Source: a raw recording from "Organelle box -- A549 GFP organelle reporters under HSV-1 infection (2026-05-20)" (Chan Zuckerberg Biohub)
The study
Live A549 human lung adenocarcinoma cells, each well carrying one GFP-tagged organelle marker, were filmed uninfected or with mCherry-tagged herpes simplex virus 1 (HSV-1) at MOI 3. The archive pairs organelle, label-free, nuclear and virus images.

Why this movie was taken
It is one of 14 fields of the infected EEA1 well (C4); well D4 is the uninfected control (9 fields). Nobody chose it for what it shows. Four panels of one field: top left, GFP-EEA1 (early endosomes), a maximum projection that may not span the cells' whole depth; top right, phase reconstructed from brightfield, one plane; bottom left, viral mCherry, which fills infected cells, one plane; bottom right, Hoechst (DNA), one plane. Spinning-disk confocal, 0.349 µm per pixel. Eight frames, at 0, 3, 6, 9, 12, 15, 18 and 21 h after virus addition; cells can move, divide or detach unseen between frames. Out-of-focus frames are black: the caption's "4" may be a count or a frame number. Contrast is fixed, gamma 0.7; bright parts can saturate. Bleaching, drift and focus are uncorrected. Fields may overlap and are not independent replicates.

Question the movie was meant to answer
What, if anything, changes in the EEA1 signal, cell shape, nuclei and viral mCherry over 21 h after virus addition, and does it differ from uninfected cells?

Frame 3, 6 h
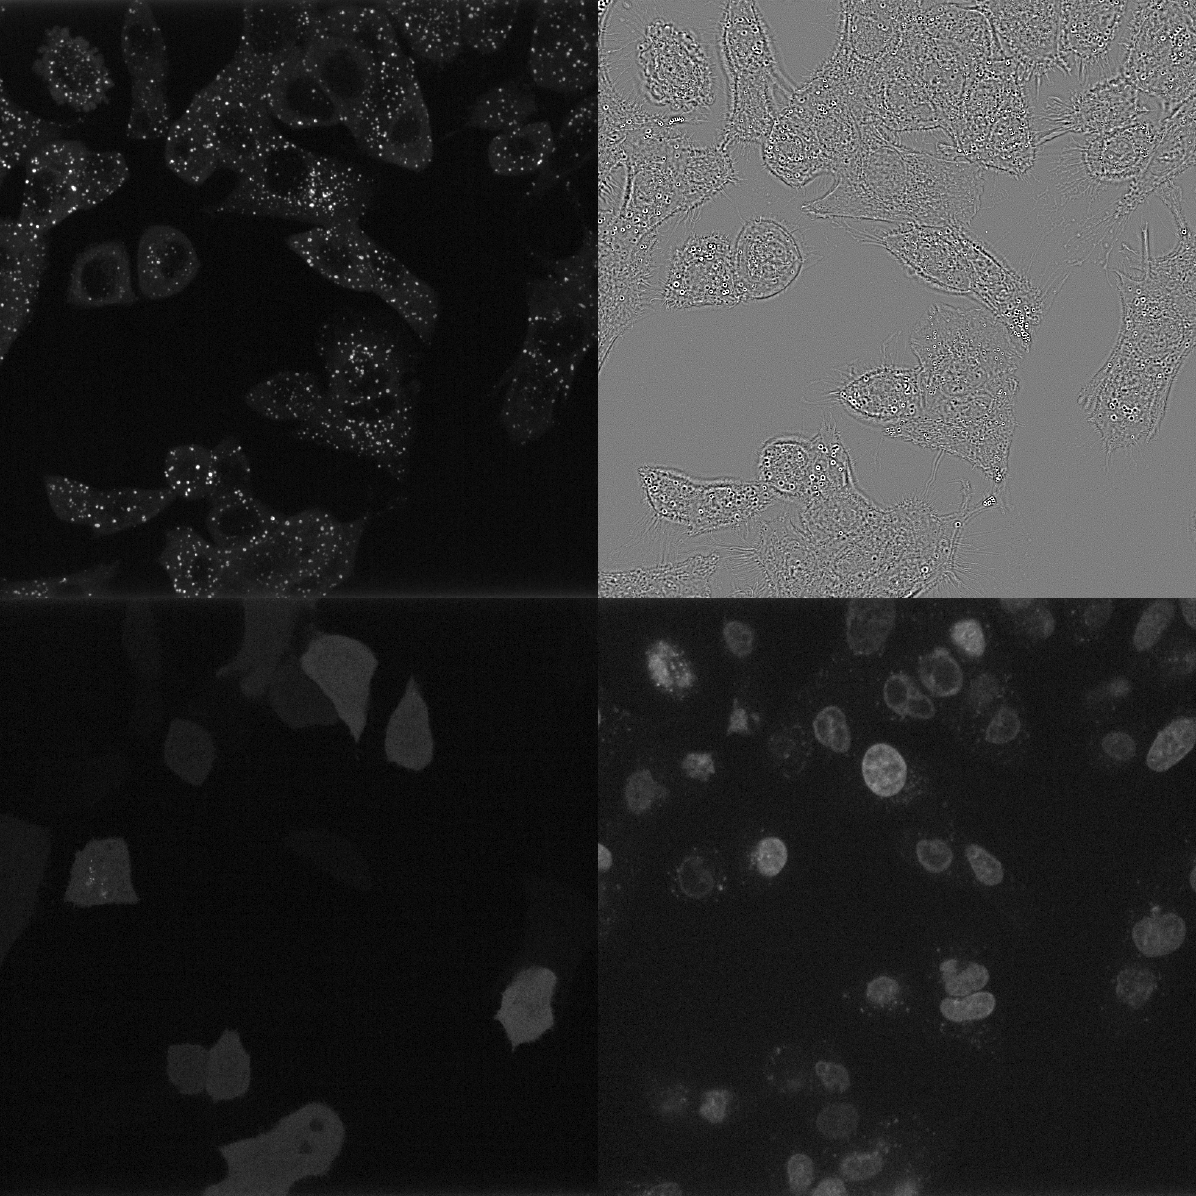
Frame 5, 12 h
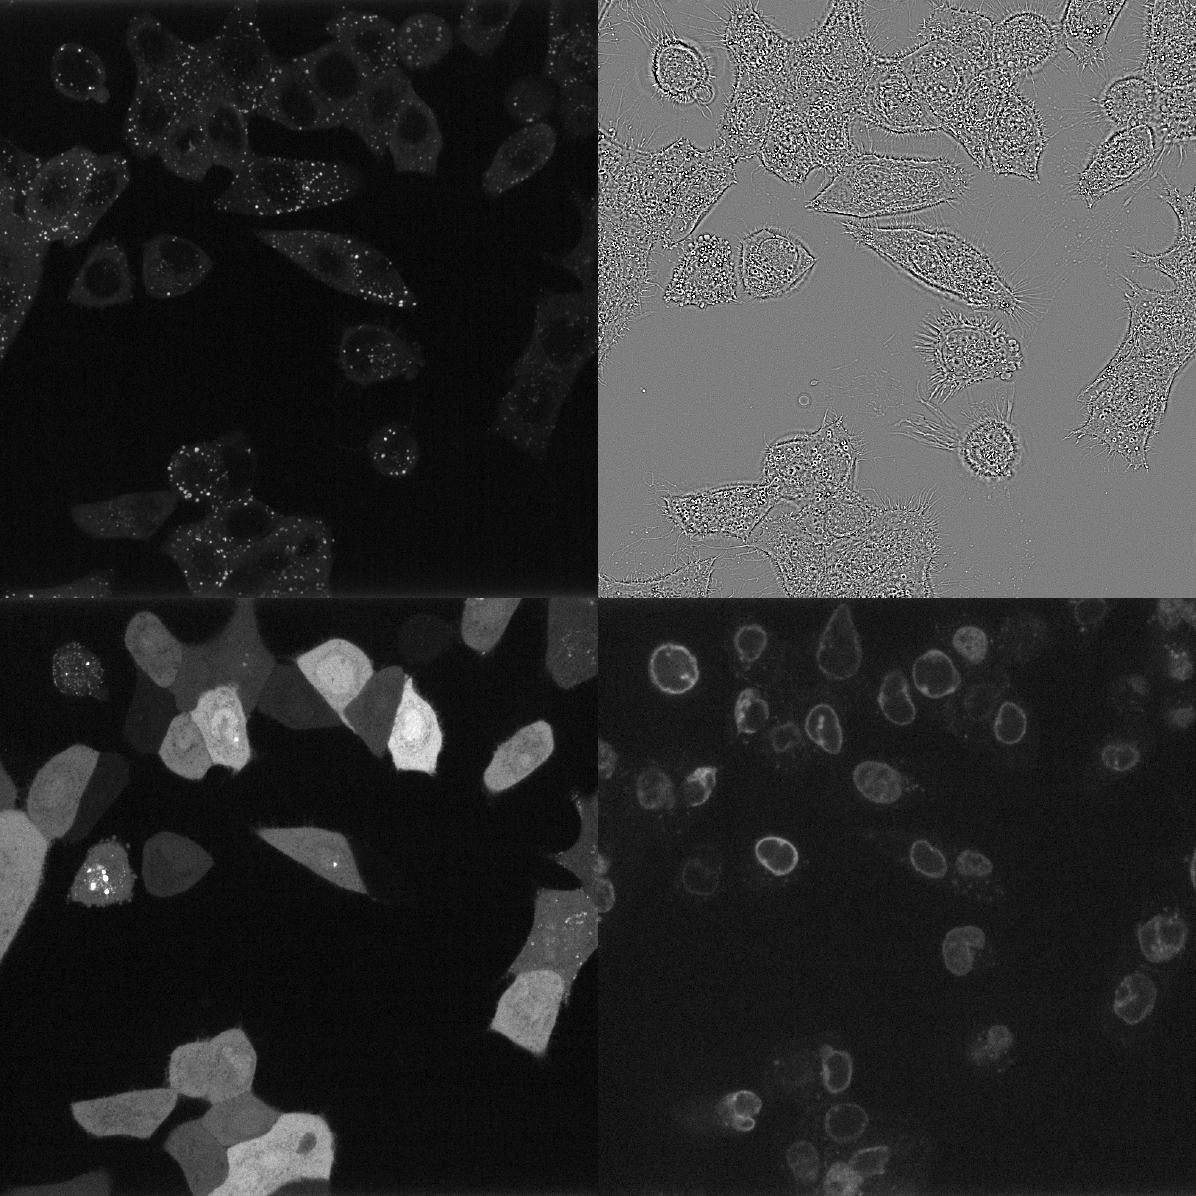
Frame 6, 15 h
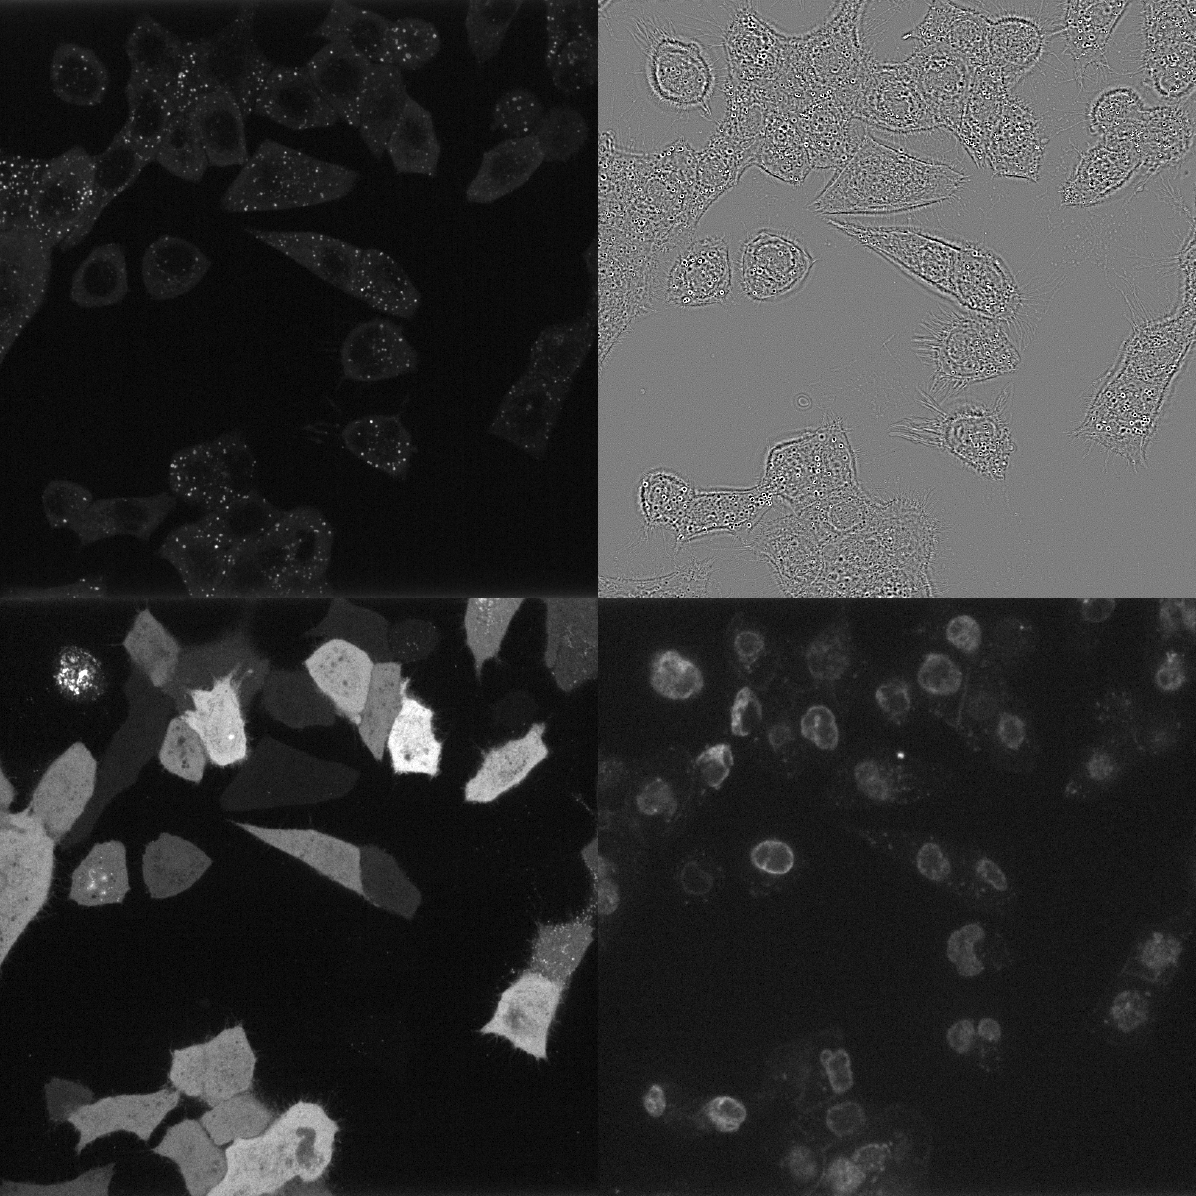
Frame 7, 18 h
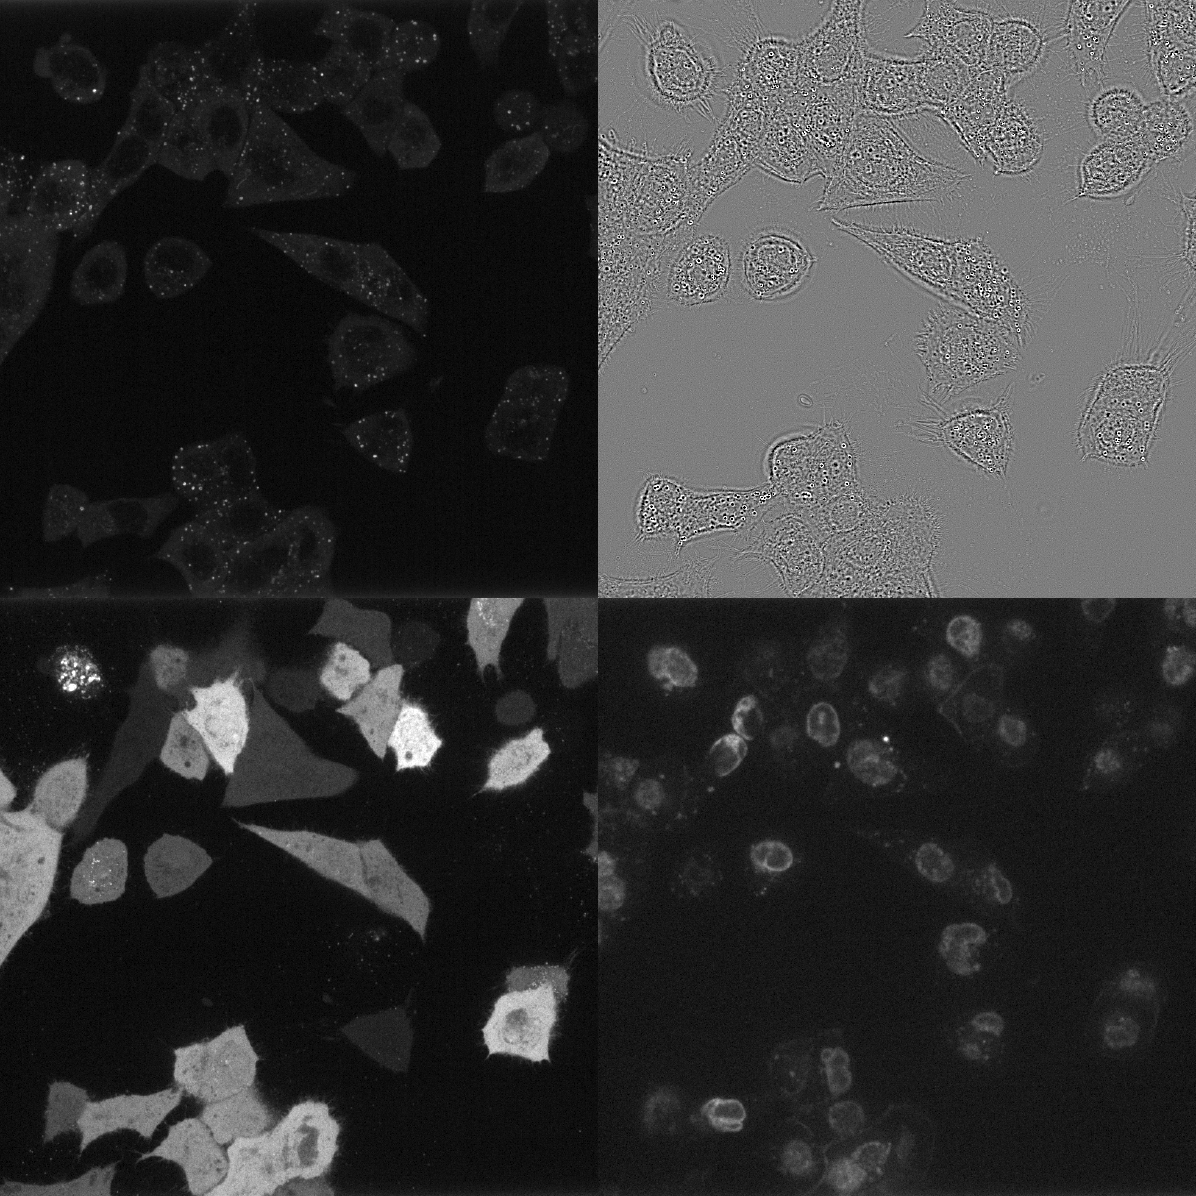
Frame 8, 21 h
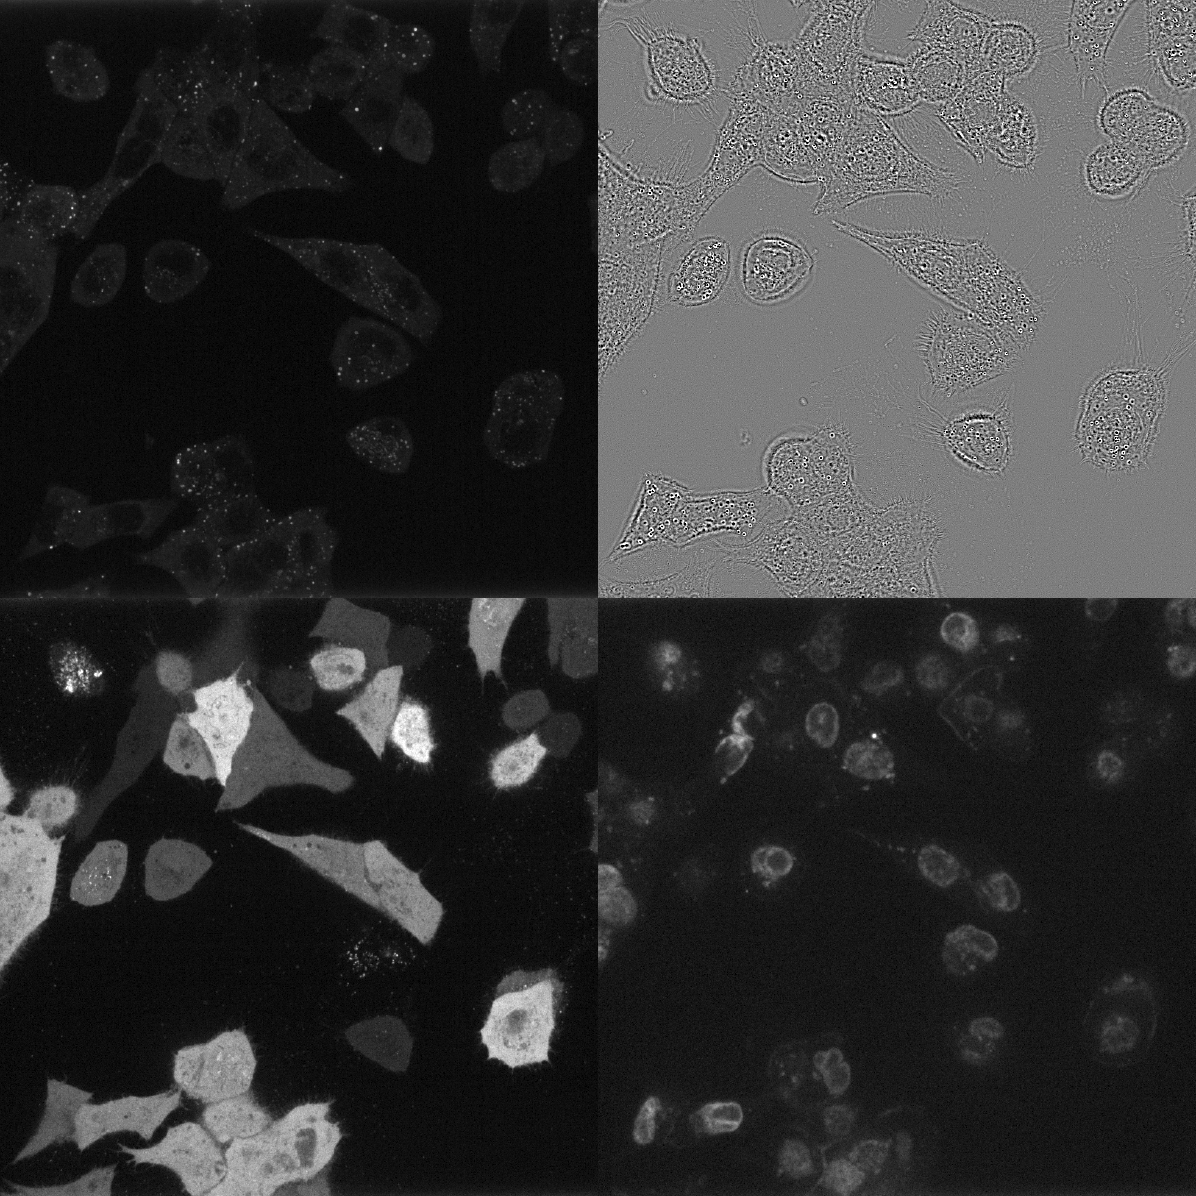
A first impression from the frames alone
Cell blebs before detectable mCherry, then holds persistent bright mCherry granules over a weak diffuse signal. Seen: the cell is flat at 3 h, round and blebbed at 6 h without detectable mCherry, and granular at 12 h with a sharp Hoechst rim. Its granules brighten by 15 h and persist to 21 h, while most infected cells fill evenly with mCherry. It does not visibly disintegrate over about 15 h, which is unlike simple rapid death. Inference: a stressed or partly restricted infection may be concentrating viral protein in aggregates, autophagosomes or lysosomes. Engulfed debris is the main alternative, but weak diffuse mCherry and the Hoechst rim favour its own infection.

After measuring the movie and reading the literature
Blebbing infected cell later fills with viral-reporter granules
One herpes-infected lung cell was round and blebbed before any viral red signal could be measured, and for at least 9 hours afterwards most of its red signal sat in clumps rather than spread evenly; this was seen once, the two events may be unrelated, and both blebbing and clumps also occur separately in other cells.

Tests that would name the cause come first, because none can be run: no death dye, lysosome, autophagy or viral-protein marker exists, and frames are 3 h apart. One measurement went against the first reading: blebbing is not specific to infection. In 1 of 2 uninfected movies a retracted, blebbed cell appears at 3 h; it is in anaphase and flat again at 6 h.

What is seen, in 1 cell of the 1 infected movie long enough to show it: a flat field at 3 h, then a round, blebbed cell at 6 h. Its mCherry excess at 6 h (+1.35±0.20) is within the range of uninfected cells (0.2-1.5), while at least ten neighbours are already red. At 12 h it is granular, by 15 h brightly clumped, and it is still in place at 21 h (coefficient of variation 1.1-1.6). The 9 h frame is black.

Own infection is the best reading. Diffuse mCherry fills GFP-positive blebs at about twice the level outside the cell at equal distance from the granules, and GFP bleed-through is excluded by the 6 h blebs. The 12 h Hoechst ring resembles infected neighbours and fits known chromatin margination. Extracellular puncta were absent from two small boxes until 15-18 h. Uptake is not excluded: a cell at (380,355) gains puncta late with little diffuse signal.

Most bright pixels overlie the nucleus (94-100% at 12-18 h, 75% at 21 h), but a round cell is nearly filled by its nucleus and the chromatin test was null or opposite after 12 h. Nuclear aggregates and lysosomes stay open. Mitotic rounding is less likely: no condensed plates, no daughters seen, though focus is poor at 6 h.

Could the data processing have made it? GFP is a projection, so it stacks blebs and puncta from different heights; it would not create mCherry granules. mCherry and Hoechst are single planes: focus can change apparent clumping, the rim and overlap. Gamma was undone; saturation was 2.5% or less. The crop and 3 h sampling can hide division or replacement.

Granules recur in other infected cells, including one traced cell without a seen blebbed stage, but fields overlap. The nearest opened paper (PMC3185536) describes HSV-triggered, then blocked, apoptosis. What is left as new is the order of events in one cell: an anecdote, with no link between blebbing and granules shown.

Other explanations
What the granules are (sub-cases of own infection, undecided):
1. Nuclear aggregates, about 30%. For: overlap with Hoechst. Against: geometry of a round cell; single planes whose heights may differ; chromatin test r=-0.12 at 12 h (null -0.11 to 0.13), then +0.18, +0.08, +0.30 at 15, 18, 21 h, the last opposite to avoidance of chromatin; granules off the Hoechst at 21 h; only 21% over the nucleus in a C4_1 cell.
2. Lysosomes or autophagosomes, about 35%. For: mCherry stays fluorescent in lysosomes. Against: no marker; no EEA1 match in imperfect masks, which speaks only to early endosomes.
Other sources:
3. Uptake of debris or virus-laden material as main source, about 20%. For: a cell at (380,355) gains puncta at 18-21 h with little diffuse signal; extracellular puncta late. Against: diffuse bleb signal, timing.
4. Dying cell or remnant with condensed protein, about 20%, may coexist with infection. For: blebs, shrinkage, low Hoechst later. Against: mCherry rises 12-15 h; outline, some EEA1 puncta and fibres to 21 h.
Cause of the 6 h blebs:
5. Mitotic rounding, about 10%. For: the uninfected anaphase cell blebs and retracts. Against: focal Hoechst maximum 384 at 6 h, no plates, versus saturated plates (1000) in that cell (different wells and focus); no daughters seen by 12 h.
6. Infection-triggered apoptotic or contractile response: plausible, no death marker.
7. Imaging artefact, under 5%.

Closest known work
Nearest: PMC3185536 (review, opened, passages). HSV triggers apoptosis during immediate-early expression and later viral products block it; blebbing occurs in sensitive cells infected with a pro-apoptotic mutant. Same: early blebbing without completed death would fit. Differs: no single-cell sequence with a reporter. Left as new: only the order of events in one cell.
PMC3432071 (opened, passages): badly tagged VP26 forms nuclear aggregates, depending on tag and cell type. Same: clumped viral fluorescence. Differs: known capsid fusion; tag unstated here.
PMC6249643 (opened, passages): live HSV-1 cytopathic effect from 8-10 h in HeLa. Differs: no such sequence in the passages read.
PMC8673650 (opened, passages): chromatin margination, explains the rim.
PMC3931630 (opened, passages): mCherry fluorescence persists in lysosomes; no virus.
PMC10374626, PMC5671993, PMC5655817 (abstracts only): HSV-1 cell-to-cell heterogeneity, onset differences over 3 h, recovery after apoptotic blebbing.

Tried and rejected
- My first statement that controls held no comparable blebbed cell was wrong: D4_6 has one at 3 h, in anaphase. Withdrawn.
- My treatment of C4_1 as a separate field was wrong: it overlaps the main field.
- Focal cell masks at 12-21 h in a check were fragmentary; redone in a check, where the 6 h mask leaks into background.
- Chromatin-texture test for an intranuclear site: borderline at 12 h, null or opposite later; several comparison-cell masks there were poor.
- Granularity ranking: dim objects at 6 h are noise-driven and touching cells were split; used only at 12 h.
- Granule/EEA1 overlap: none evident, but one plane against a projection.
- Searches found no direct match.

